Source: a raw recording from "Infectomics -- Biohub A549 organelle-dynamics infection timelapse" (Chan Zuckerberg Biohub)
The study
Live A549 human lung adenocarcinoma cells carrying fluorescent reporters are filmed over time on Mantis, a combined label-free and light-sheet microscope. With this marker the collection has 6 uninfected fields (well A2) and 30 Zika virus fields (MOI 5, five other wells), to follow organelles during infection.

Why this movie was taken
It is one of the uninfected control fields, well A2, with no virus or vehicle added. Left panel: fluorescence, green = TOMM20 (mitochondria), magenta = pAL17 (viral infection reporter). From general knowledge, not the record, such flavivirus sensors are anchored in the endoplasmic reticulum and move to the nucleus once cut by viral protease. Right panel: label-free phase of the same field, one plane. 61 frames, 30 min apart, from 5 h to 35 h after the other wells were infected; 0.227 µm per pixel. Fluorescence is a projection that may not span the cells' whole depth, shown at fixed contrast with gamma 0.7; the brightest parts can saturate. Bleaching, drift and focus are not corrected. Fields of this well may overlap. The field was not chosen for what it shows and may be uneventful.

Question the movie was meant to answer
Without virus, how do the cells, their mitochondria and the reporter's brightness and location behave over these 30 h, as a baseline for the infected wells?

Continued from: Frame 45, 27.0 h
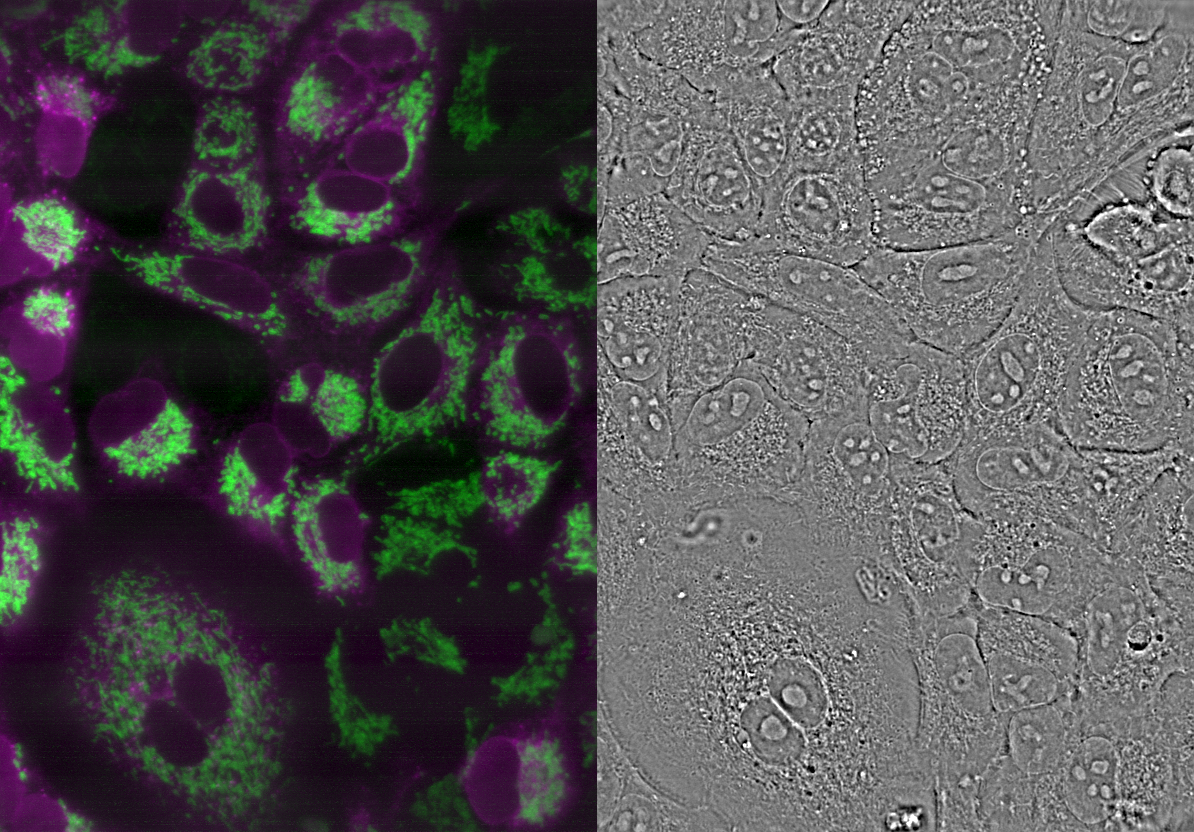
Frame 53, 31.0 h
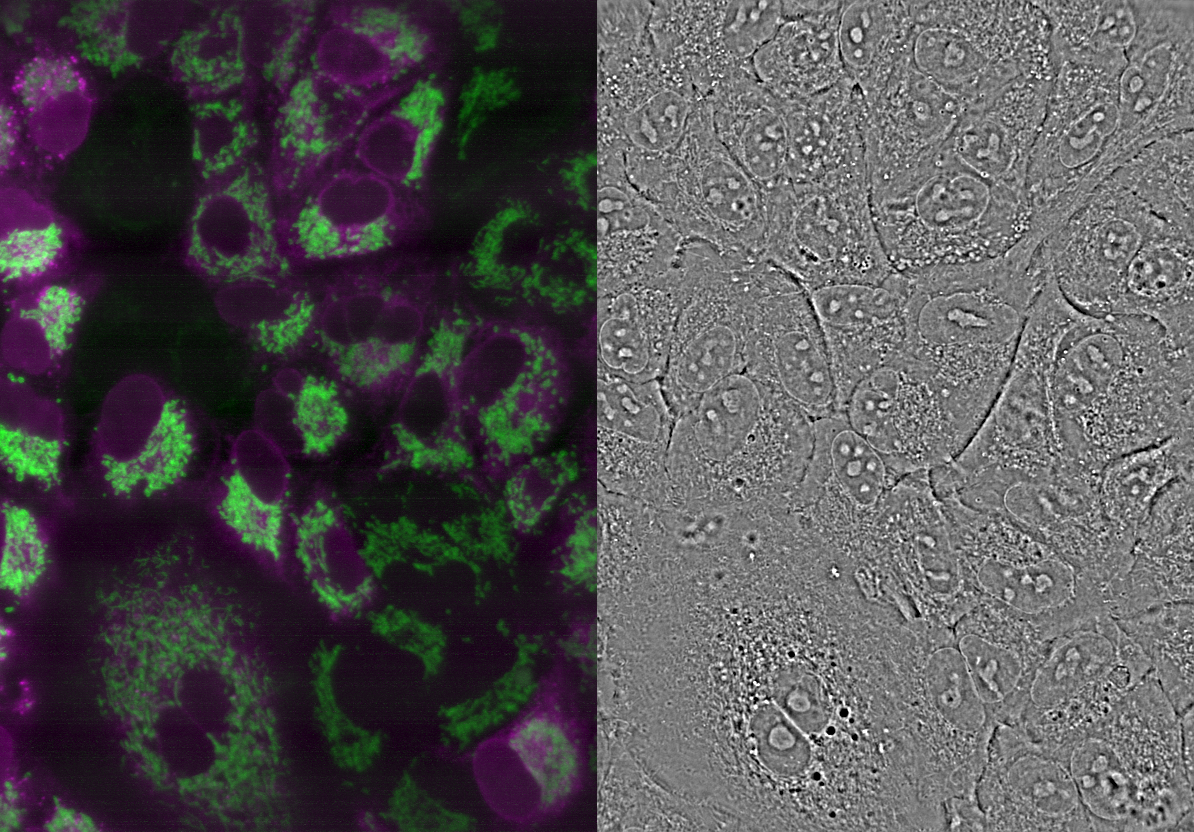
Crowding and migration dominate this interval, and I see no clear new mitosis, so division here comes in bursts rather than steadily. The two daughters at the right edge had flattened by about 28.5 h without virus. One lies beside the undivided neighbour, whose nucleus still has its ring of dark globules, so the two close nuclei there belong to different cells, each with mitochondria curving around it.

The elongated cell beside the near-markerless pair holds its long tail, lined with mitochondria, until 29.5 h, then shortens by 30.5 h. Its tubules end as one patch beside the nucleus, probably carried in by rear retraction, while the pair's cell border advances into the space. Its neighbour's mitochondrial ring shifts to one side from 28.5 h, and another ringed cell narrows, its network splitting around the nucleus. Perinuclear asymmetry can thus arise from packing alone.

pAL17 shows no general nuclear shift. The giant cell steadily gains small dark globules of about 2 µm from roughly 28.5 h onward, while its network persists.

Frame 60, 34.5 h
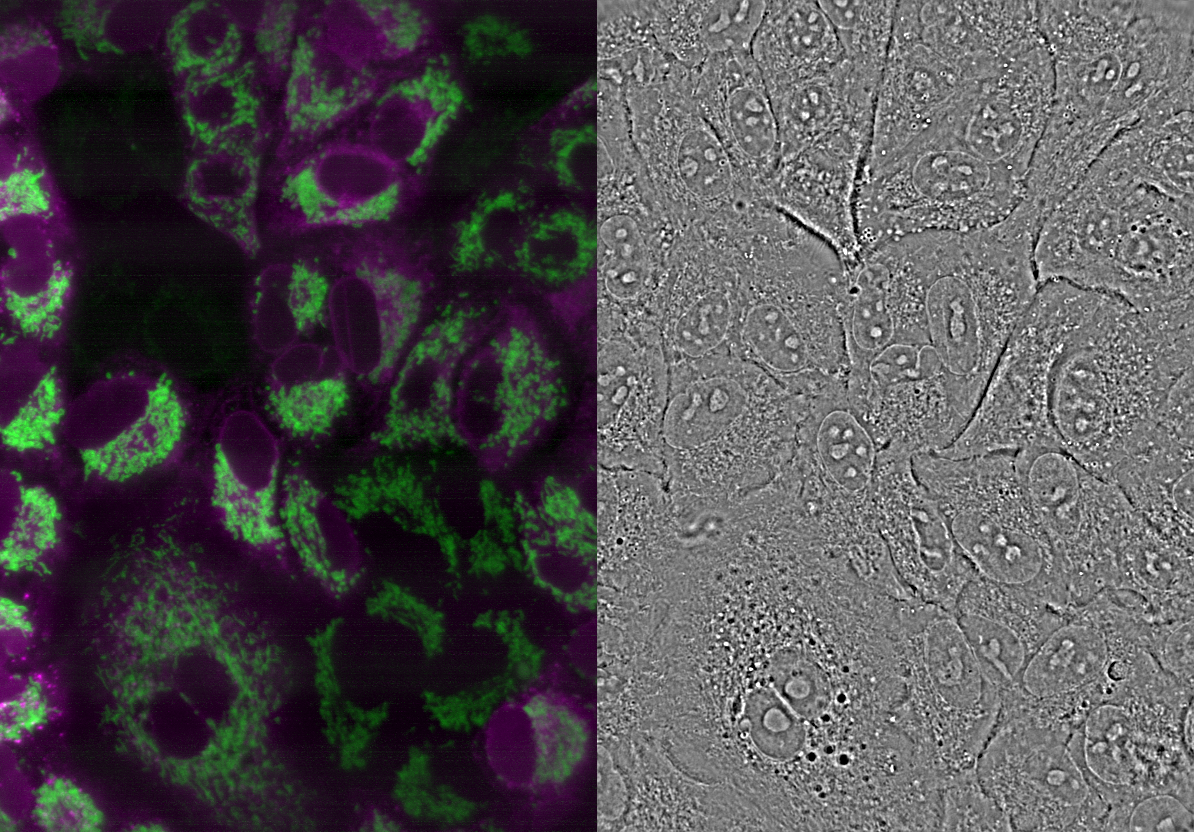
Near the end of this control, the cells keep repacking without virus, and I again see no clear mitosis: the nuclei in view stay outlined, with nucleoli. In the cell beside the two small reporter-positive cells, the oval nucleus turns roughly a quarter turn, mostly by 33.0 h, and its mitochondria move from below it to its flank. Microtubule motors may have turned nucleus and organelles together, though pressure from neighbours could do the same. A pAL17-lined groove along that nucleus at 34.5 h is probably a nuclear-envelope fold.

The lower small cell also swings its nucleus above its mitochondrial patch. The lowest ringed cell changes abruptly after 34.0 h, narrowing to a point between sharpened borders, its tubules drawn into the taper; local contraction is likely.

The giant cell now carries many small dark globules on all sides of its nuclei, none near the 4 µm of the early vacuoles. Accumulating vacuoles in a cell that never divides could reflect ageing or stress, but nothing here identifies them. pAL17 still shows nuclear interiors and rims without a field-wide shift, and mitochondria remain largely networked: the baseline is varied placement without collapse.

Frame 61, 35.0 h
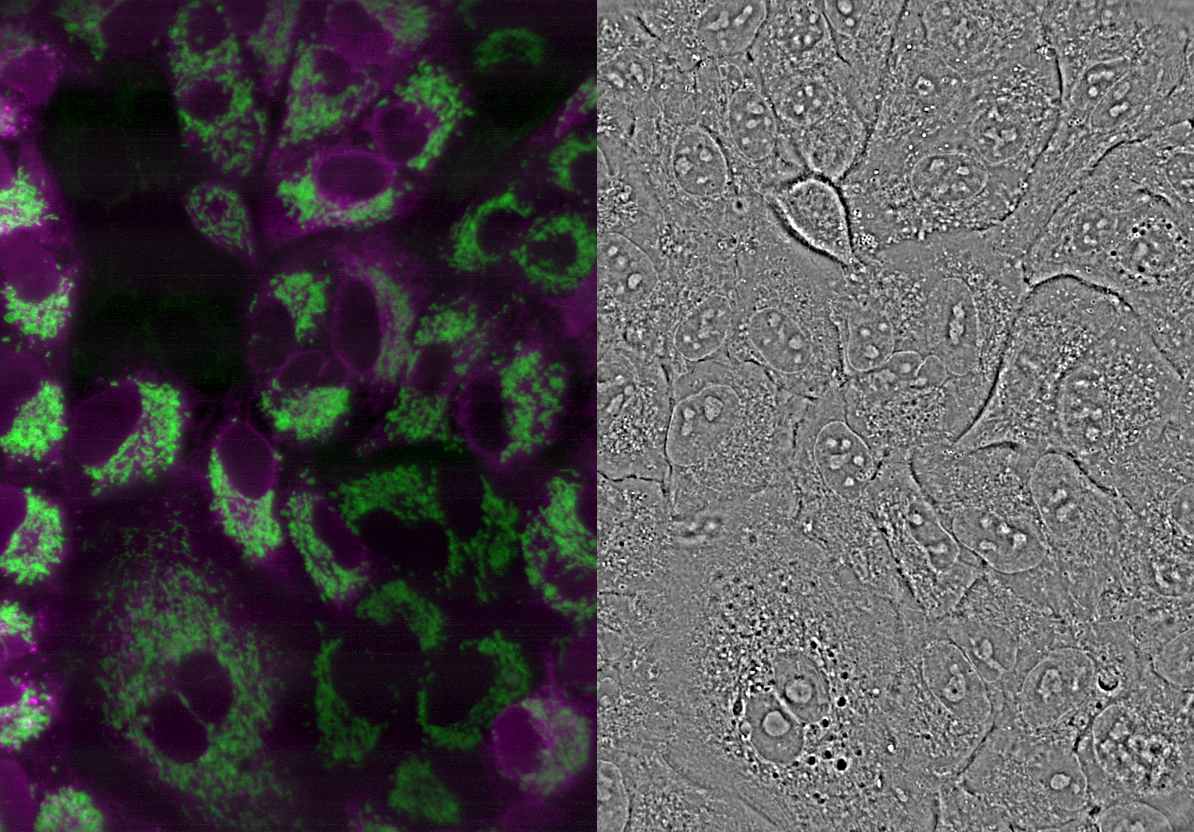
The lowest ringed cell carries its contraction through the whole body: within half an hour its broad taper becomes a small, thick-edged teardrop, separate from the cells above. Cortical actomyosin is probably pulling in its margins, so the local contraction I proposed at 34.5 h was too limited. Its mitochondria remain tubular around a small TOMM20-poor centre. This could be early mitotic rounding, a transient contraction or early death, but with no plate, cleavage or blebbing visible, the film ends before its fate is known. The ringed cell above spreads its mitochondria into the vacated space.

In the cell beside the small reporter-positive pair, the pAL17 groove is gone, so that presumed nuclear fold was transient or left the imaged depth. Its right-hand neighbour's network parts into two masses around the nucleus.

The giant cell keeps its network, nuclear seam and dark globules. pAL17 again marks nuclear interiors and rims without a field-wide shift, so over 30 h without virus, division and crowding reshape cells but no sustained collapse or reporter relocation appears.

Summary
Without virus, these A549 cells remain a crawling, dividing population whose mitochondria are repeatedly rearranged. About sixteen divisions are visible between 6.5 and 27 h, including in cells nearly lacking both markers. Dividing cells round up, disperse mitochondria as short tubules, then gather them around or beside daughter nuclei in about one to two hours (6.0–7.0, 10.5–12.5, 12.5–17.0 h). Smooth nuclear pAL17 is lost and returns after several divisions, probably by re-import once the envelope reforms. One cell with two nuclear compartments apparently divided three ways by 7.5 h; two other paired nuclei proved to be neighbouring cells, because only one nucleus of each pair entered mitosis (25.5–27.0 h). The open space at the top closed by 21 h; afterwards crowding grew, with no clear new mitosis after 27 h. The giant binucleate cell never divided and kept an extended network while its pAL17 puncta faded away. A contracted cell's fate was unresolved at the end.

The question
Largely, as a qualitative baseline. Mitochondria stay mostly tubular in rings, caps or split masses, without population-wide fragmentation or collapse; mitosis, packing and contraction can mimic infection effects. Smooth nuclear pAL17 is present from the start but does not build up: in the giant cell it falls about threefold over 30 h. Brightness is not a steady baseline. Mean field pAL17 falls by about half and TOMM20 by about a third between 5 and 18.5 h, then both change little until a further slight fall near the end. The giant cell's nuclear-to-cytoplasmic pAL17 ratio rises from about 0.5 to 0.7 by 13 h, as its cytoplasm fades faster, then stays near 0.6–0.7, so a modest rise in ratio is possible without protease. The other uninfected fields also fade. In one Zika-infected field (well B2) many nuclei instead become uniformly bright by 20 h, and smooth bright reporter area rises from 1.5 to about 3% of the field while all five control fields opened fall well below 1% by 30 h. Strong, sustained nuclear brightening therefore separates infection from this baseline better than nuclear signal or ratio alone. Bleaching and falling expression cannot be separated here, some control fields overlap, and only one infected field was compared.

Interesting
First, pAL17 puncta fade even in the non-dividing giant cell, so dilution by division cannot be the whole explanation: their contrast has dropped about tenfold by 35 h, a minimum because the brightest were saturated at first. TOMM20 there falls by about 60%. Bleaching, lower expression or turnover of reporter aggregates are possible. I am confident of the fading, not its cause; compare unexposed cells at 35 h, vary illumination, and co-stain ER and lysosomes.

Second, a binucleate cell apparently divided into three by 7.5 h. Both nuclei entered one mitosis, and by 9.5–10.5 h each of the three products had its own nucleus. Tetraploid cells with extra centrosomes are known to divide this way, giving highly aneuploid daughters prone to arrest or death (PMC10413984), which could feed A549 heterogeneity. I am fairly confident of three nucleated products, less so of the tripolar spindle or of their permanence. DNA and centrosome markers with longer tracking would test this.

Third, the giant cell makes phase-dark globules in two phases: a few large ones reach about 4 µm at 11.5–12.5 h, in gaps lacking both markers, and shrink within two hours; then many small ones of about 2 µm accumulate from roughly 28.5 h to the end. Being dark where dense nucleoli are bright, they are more likely fluid vacuoles than lipid droplets, but I am unsure. Dextran uptake, LAMP1 and neutral-lipid dyes would discriminate, and senescence or DNA-content assays could explain its arrest.

